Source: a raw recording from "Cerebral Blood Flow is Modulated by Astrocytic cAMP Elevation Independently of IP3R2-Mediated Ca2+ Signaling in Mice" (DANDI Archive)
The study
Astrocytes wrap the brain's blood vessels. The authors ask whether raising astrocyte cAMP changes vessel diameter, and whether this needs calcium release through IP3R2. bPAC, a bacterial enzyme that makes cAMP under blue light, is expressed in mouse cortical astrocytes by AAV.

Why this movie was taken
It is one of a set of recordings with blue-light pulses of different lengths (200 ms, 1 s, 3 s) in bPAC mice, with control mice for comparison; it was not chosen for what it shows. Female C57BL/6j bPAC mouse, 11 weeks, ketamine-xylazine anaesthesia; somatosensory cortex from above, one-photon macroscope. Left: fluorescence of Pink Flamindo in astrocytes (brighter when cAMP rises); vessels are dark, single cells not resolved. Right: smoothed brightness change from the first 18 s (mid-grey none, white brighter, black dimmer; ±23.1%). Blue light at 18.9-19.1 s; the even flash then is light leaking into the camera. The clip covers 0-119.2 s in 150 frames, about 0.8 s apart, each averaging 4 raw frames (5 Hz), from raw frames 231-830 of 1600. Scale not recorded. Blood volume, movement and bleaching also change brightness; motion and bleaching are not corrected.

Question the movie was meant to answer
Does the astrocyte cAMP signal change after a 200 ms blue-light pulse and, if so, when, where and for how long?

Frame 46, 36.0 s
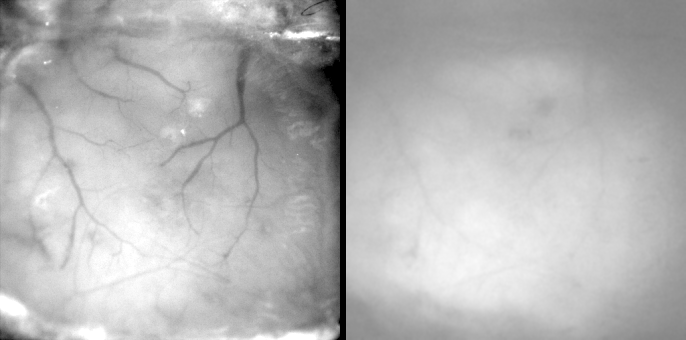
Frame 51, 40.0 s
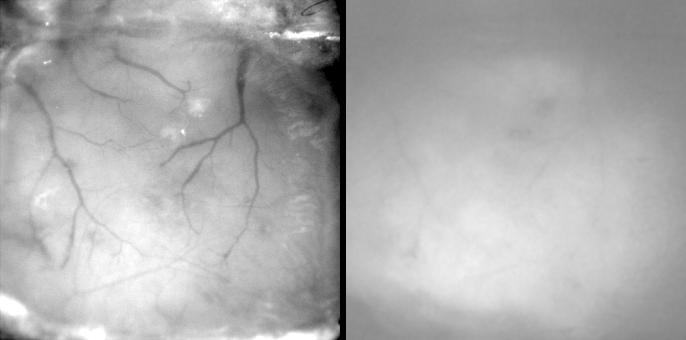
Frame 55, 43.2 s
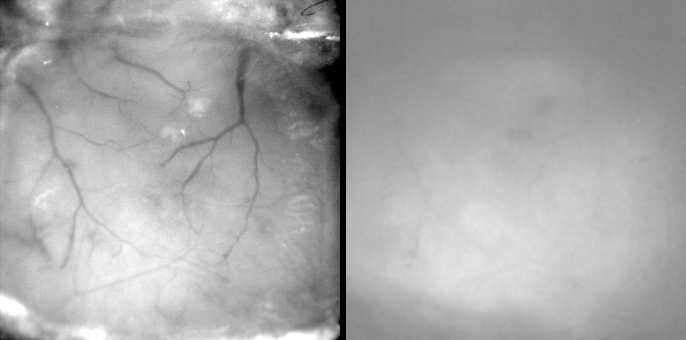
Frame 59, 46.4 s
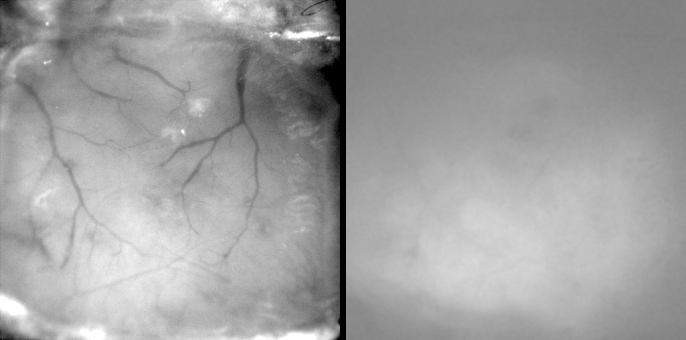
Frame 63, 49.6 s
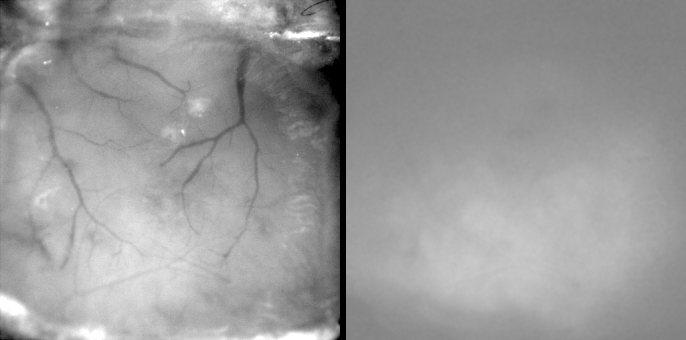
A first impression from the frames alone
Astrocyte regions with nearly the same peak clear cAMP at different speeds. Seen: the left cortex (peak about 17%) keeps about 4% at 52 s, while the lower-right cortex (peak about 16%) keeps nearly 8% and is the last to reach rest. The original core, which peaked near 23%, gets there earlier. Peak size alone therefore does not set duration. The notes record the same early/late map after a 1 s pulse in this mouse, so it is not trial noise. Inference: local phosphodiesterase activity, bPAC level relative to sensor level, or the depth of the responding tissue may differ. If breakdown differs, neighbouring astrocyte territories would turn one brief stimulus into cAMP signals of different length. Different sensor filling at equal fractional brightness, or uneven blood absorption, could mimic this.

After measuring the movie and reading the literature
Cortical cAMP signal outlasts its peak size unevenly
In one mouse filmed twice, one part of the cortex held its astrocyte cAMP signal about 30% longer than another with a similar peak; uneven blue light or uneven enzyme level may explain this, but neither has been proved, and different cAMP breakdown has not been shown.

The cause of this difference could not be tested. PF6's light profile, bPAC expression and cAMP breakdown were not measured, and the control checks that could be run only partly support a light explanation.

What is seen is firm but narrow. In 2 of 2 movies of one mouse, the lower-right cortex holds its astrocyte cAMP signal longer than the left although it peaks no higher: half-decay 34.9 against 27.0 s after 200 ms of light, 54.9 against 44.6 s after 1 s. The two half-decay maps correlate at r=0.97. In 2 of 2 other mice given 200 ms, the lower cortex also outlasts the upper, but the lower-right excess shrinks to 1.7 and 1.5 s. The 3 s movie is clipped; the one control shows no lasting response.

The projection could not have made the difference: drift, motion and clipping do not touch these areas, and the unsmoothed panel agrees. Averaging four raw frames (0.8 s) is short beside an 8 s difference. But each one-photon pixel sums cells over depth, and scattered light mixes neighbours, which could shape the decay. The excerpt starts at raw frame 231, so earlier bleaching is unseen; the 1 s signal ends close to the clip's end.

Uneven cAMP production is my leading explanation. A light-related frame in the control predicts the PF6 maps (r=0.92, 0.93), and slow areas approach their peak sooner, which slow clearance alone would not give. A fast area given 1 s of light behaves nearly like the slow area given 200 ms.

Much speaks against light alone. A plain gradient predicts the main map equally well (R2 0.89 against 0.85); random smooth maps reach 0.91 at the 99th percentile. After removing a plane, the light map keeps r=0.62 and 0.78 in PF6 but 0.19 and 0.23 in the other 200 ms mice; the control's second leak frame keeps only 0.18 and 0.05. PF6's own first leak frame does not separate left from lower right. A stretch fits better than a shift. The spatial slope matches the pulse-length slope in one movie (12.9 against 11.8 s per e-fold) and not the other (22.8 s). No kinetic model reached noise.

The mouse-specific part fits uneven bPAC expression, and does not exclude different breakdown. The nearest paper opened, on whole hearts, found equal peaks with slower decay at the base in females and linked it to phosphodiesterase. What is new here is only a similar-looking pattern in the cortex of one mouse, without a cause.

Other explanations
1. Regional phosphodiesterase/clearance difference, 0.15: for - stretch beats shift (RMS 0.016 v 0.051); free-clearance kinetic model fits better than free-dose (0.74 v 0.88; both free 0.70; noise 0.1-0.2, all misspecified); lower-right excess is specific to PF6, which a lamp does not predict. Against - slow areas rise sooner. No inhibitor test exists.
2. bPAC level or bPAC:sensor ratio, 0.30 (counted within the best explanation): for - mouse-specific patterns, including a round fast patch in rec_16130220 (26.3 s v 31.8-33.4 s). No histology.
3. Depth mixing, 0.10 as main cause: for - at equal brightness decay is slower after the 1 s pulse in most areas (left at 10%: 0.71 v 0.54 %/s), so decay does not depend on brightness alone.
4. Blood absorption, about 0.05: control <0.5% after light, but vessels in PF6 were not measured and bPAC-driven dilation is absent in controls.
5. Bleaching, motion, clipping or averaging, <0.02 for the left/lower-right difference.

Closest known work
Nearest: PMC9858506 (opened, passages): whole mouse heart, no regional difference in maximal cAMP response but slower decay at the base than the apex in females, tied to higher apical phosphodiesterase activity. Same: equal peak, different decay. Differs: heart, noradrenaline, clearance tested, no regional difference in rise time, whereas here rise differs. Left as new: only that such a pattern appears in cortical astrocytes of one mouse after bPAC, cause unknown.
PMC5544736 (opened, passages): bPAC with Pink Flamindo in HeLa cells; peak and duration depend on light duration; not spatial. PMC8522238 (opened, passages): longer pulses give larger, longer cAMP currents in neurons expressing PACmn; photocurrent amplitude saturates (bPAC and PACmn). PMC6981284 (opened, passages): cell-to-cell differences in cortical astrocyte response size, not regional decay. PMC10487464 (opened, passages): blue LED mounted on a macroscope, about 2x2 mm; a comparable set-up, not evidence on this light profile.

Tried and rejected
Peak as sole predictor of duration (linear R2 0.20/0.22; beyond a plane it is related: partial r 0.54/0.70). Light gradient as near-complete explanation: withdrawn after the plane and smooth-map controls. Kinetic models: none fits to noise. PF6's drop after the 1 s pulse as light map: mixed with rising cAMP (negative in several areas; r with t50 0.37/0.22). 3 s mouse end-of-pulse drop: clipped centre. Frame 25 rise fraction: mixed with leak (r 0.33/0.19). Frame 24 leak in 200 ms movies: absent. Baseline brightness: r=0.12/0.31.

